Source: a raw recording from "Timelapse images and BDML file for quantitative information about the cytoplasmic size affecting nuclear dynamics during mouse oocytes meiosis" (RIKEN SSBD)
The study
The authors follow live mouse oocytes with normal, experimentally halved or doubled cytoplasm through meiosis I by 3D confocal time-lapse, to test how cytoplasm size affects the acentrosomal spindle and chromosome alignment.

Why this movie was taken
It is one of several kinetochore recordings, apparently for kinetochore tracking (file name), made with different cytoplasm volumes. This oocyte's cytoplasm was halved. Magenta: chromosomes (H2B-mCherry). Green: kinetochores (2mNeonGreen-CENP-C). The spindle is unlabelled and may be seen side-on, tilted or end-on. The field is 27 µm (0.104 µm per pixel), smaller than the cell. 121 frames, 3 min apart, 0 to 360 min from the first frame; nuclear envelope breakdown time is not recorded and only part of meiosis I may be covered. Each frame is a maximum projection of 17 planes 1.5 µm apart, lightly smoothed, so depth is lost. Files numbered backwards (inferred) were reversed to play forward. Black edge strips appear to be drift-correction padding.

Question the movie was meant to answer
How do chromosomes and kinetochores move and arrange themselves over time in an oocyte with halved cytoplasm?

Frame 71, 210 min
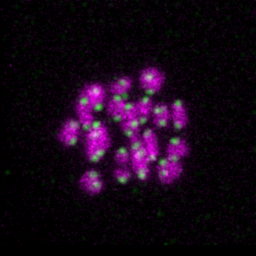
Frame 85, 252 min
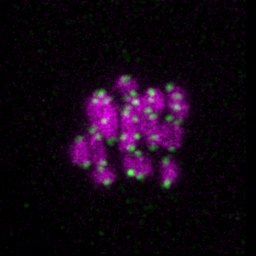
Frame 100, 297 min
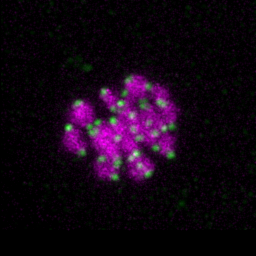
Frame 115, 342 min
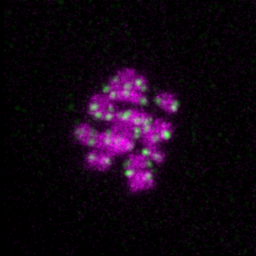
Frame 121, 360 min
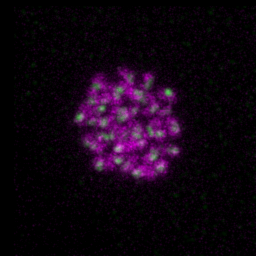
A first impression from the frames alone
Faint CENP-C-channel haze on opposite sides of the plate may mark the two poles of the unlabelled spindle. Seen: weak diffuse patches in the kinetochore channel lie away from all chromatin. They appear above, and more weakly below, the group at 255 min, above it at 267-276 min, and on both sides at 297, 318 and 327 min. Paired patches sit roughly symmetrically about the chromosomes, along the line joining opposite kinetochore edges, and perpendicular to the plate at 327 min. Their axis turns counterclockwise from near vertical to diagonal, as the kinetochore axes do. Read by eye, the patches are roughly 17-18 µm apart at 255-297 min and about 20 µm at 318-327 min. Random specks should not track the spindle axis. Inference: reporter, or autofluorescent or vesicular material, collects at the acentrosomal poles. The notes treat the spindle as invisible, so this could give pole positions, spindle length and tilt in a halved oocyte, and could help separate tilt from real loosening. CENP-C is a centromere protein, so pole enrichment would itself be unexpected.

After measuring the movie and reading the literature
Faint kinetochore-channel glow at likely spindle poles
In three of six recordings of mouse egg cells labelled only for chromosomes and kinetochores, two faint patches of kinetochore-colour light sit on opposite sides of the chromosomes, where the unlabelled spindle's poles should be, and turn with the chromosomes.

A mouse oocyte builds its first meiotic spindle without centrosomes, and here the spindle is unlabelled. The first reader proposed that faint kinetochore-channel patches mark its poles. The patches are real; their position fits poles; what glows is unknown. No pole marker or reporter-free oocyte exists in the dataset, so the deciding tests could not be run.

In the main movie the two brightest off-chromatin patches lie opposite each other in 29 of 29 frames from 84 to 112, against 14 of 83 before; the same search on the histone channel gives 4 of 29. Their axis turns from 102 to 136 degrees and lies a median 6 degrees from the time-smoothed kinetochore axis, 19 without smoothing. The patches are about 10% as bright as kinetochores.

They recur in a second halved oocyte, L2 (43 of 49 frames), and in a normal one, L24 (32 of 36), with axes 8 and 10 degrees from the smoothed kinetochore axis. In L2 the separation grows from about 16 to 19 um, as in a lengthening spindle; the trend is not significant in the other two. Halving the cytoplasm is therefore not required.

Several results count against a simple account. Halved oocyte L10 has no strong pair in 31 frames, although artificial in-plane patches of 10% were recovered in 29 of 31. The electrofusion control and the doubled oocyte cannot be judged: such patches were recovered in only 18 of 52 and 8 of 34 frames. Before its spindle aligns, L24 already has strong opposed patches in 11 of 69 frames, off the kinetochore axis. The histone channel is slightly raised at the patches in two movies. Axis agreement is poor in some frame blocks.

Could processing have made this? Maximum projection and smoothing turn noise into soft specks and hide depth, and centring on chromatin holds the middle still; none predicts opposed patches that turn with kinetochores in green only. Windows were chosen after seeing the tracks, but no time-shifted axis matched better in main or L2 and 1% did in L24. Alignment averages could sharpen a weak pattern, so the single-frame counts carry the claim. Separations are lower bounds.

I favour reporter in pole material (about 40%) narrowly over autofluorescent organelles (35%). The nearest paper opened is CENP-V at oocyte MTOCs and poles (PMC8586017), a different protein; Cep192-marked MTOCs regroup similarly (PMC4501430). The dataset's own paper could not be read. No report of CENP-C at poles was found. Co-imaging with Cep192, beside uninjected oocytes, would decide.

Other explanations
1. Green autofluorescent or vesicular material at the poles (about 35%). For: soft, granular, differs between oocytes (3 of 4 testable); slight red rise in main and L24. Against: green rises about 8-fold, red at most 19%, and red falls in L2. Test needed: uninjected oocytes; none available.
2. A second green pole label such as Cep192 (about 10%). For: cap shape. Against: very dim; the record lists only CENP-C here. Not testable.
3. Kinetochore protein carried poleward (about 8%). For: mostly after bivalents orient in main and L2. Against: L24 has patches earlier; no streaks seen.
4. Non-polar cytoplasmic material that happens to lie on opposite sides and rotates with the spindle (about 5%). Against: three oocytes with axis agreement.
5. Noise, padding, or H2B bleed-through (about 2%). Against: the same search on H2B gave 0 of 29, 0 of 49, 0 of 36 strong opposed pairs. Early diffuse green in L24 that overlaps chromatin is not counted.

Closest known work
PMC8586017 (opened), nearest: CENP-V-GFP at centromere regions, MTOCs and spindle, enriched at poles of mouse oocytes. Same: a CENP-named reporter at oocyte poles. Differs: a microtubule-binding protein, not CENP-C. Left as new: opposed off-chromatin signal in the CENP-C channel.
PMC4501430 (opened): Cep192-marked MTOCs fragment, then regroup into two poles. Same: gathering at two poles. Differs: a true MTOC marker.
PMC7253481 (opened): tdTomato-CENP-C as kinetochore marker in mouse oocytes; the passages read do not mention pole signal.
PMC7868151 (opened): CENP-C immunisation; keyword passages gave nothing on poles.
PMC8942963 (not opened, abstract): CENP-C immobile at mitotic kinetochores in DT40 cells. PMC10156168 (not opened, abstract): CENP-C recruits PLK-1 in C. elegans oocytes.
Searches for CENP-C at poles found no report; only titles and abstracts of open papers are covered.

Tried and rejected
Noise or random specks: search on H2B and earlier frames gave few strong opposed pairs; a random-rotation average mostly removed the peaks, one draw only, some spots left in the main movie. H2B bleed-through as the whole signal: no matching tracks, though a small red rise exists in two movies. A halved-only effect: rejected by one normal control. Early green on L24 chromatin as MTOCs: rejected, overlaps chromatin.
Withdrawn from the first draft: 'appears only after bivalents orient' (L24 contradicts it); informative absence in EF control and doubled L2 (injection failed there); the L24 null window 46-62, which left out its positive early frames. EF control has a weak axial excess at 11-15 um in the aligned average (ratio 1.2, 73% of frames), but the patch search found only 1 of 52 strong pairs, so it is not counted.
Not settled: late onset in main as tilt or build-up (kinetochore order 0.34 at 60-80, pole excess 1.74 v 1.64). Effect of cytoplasm on spindle length: not attempted, 2D lengths and one clear control.

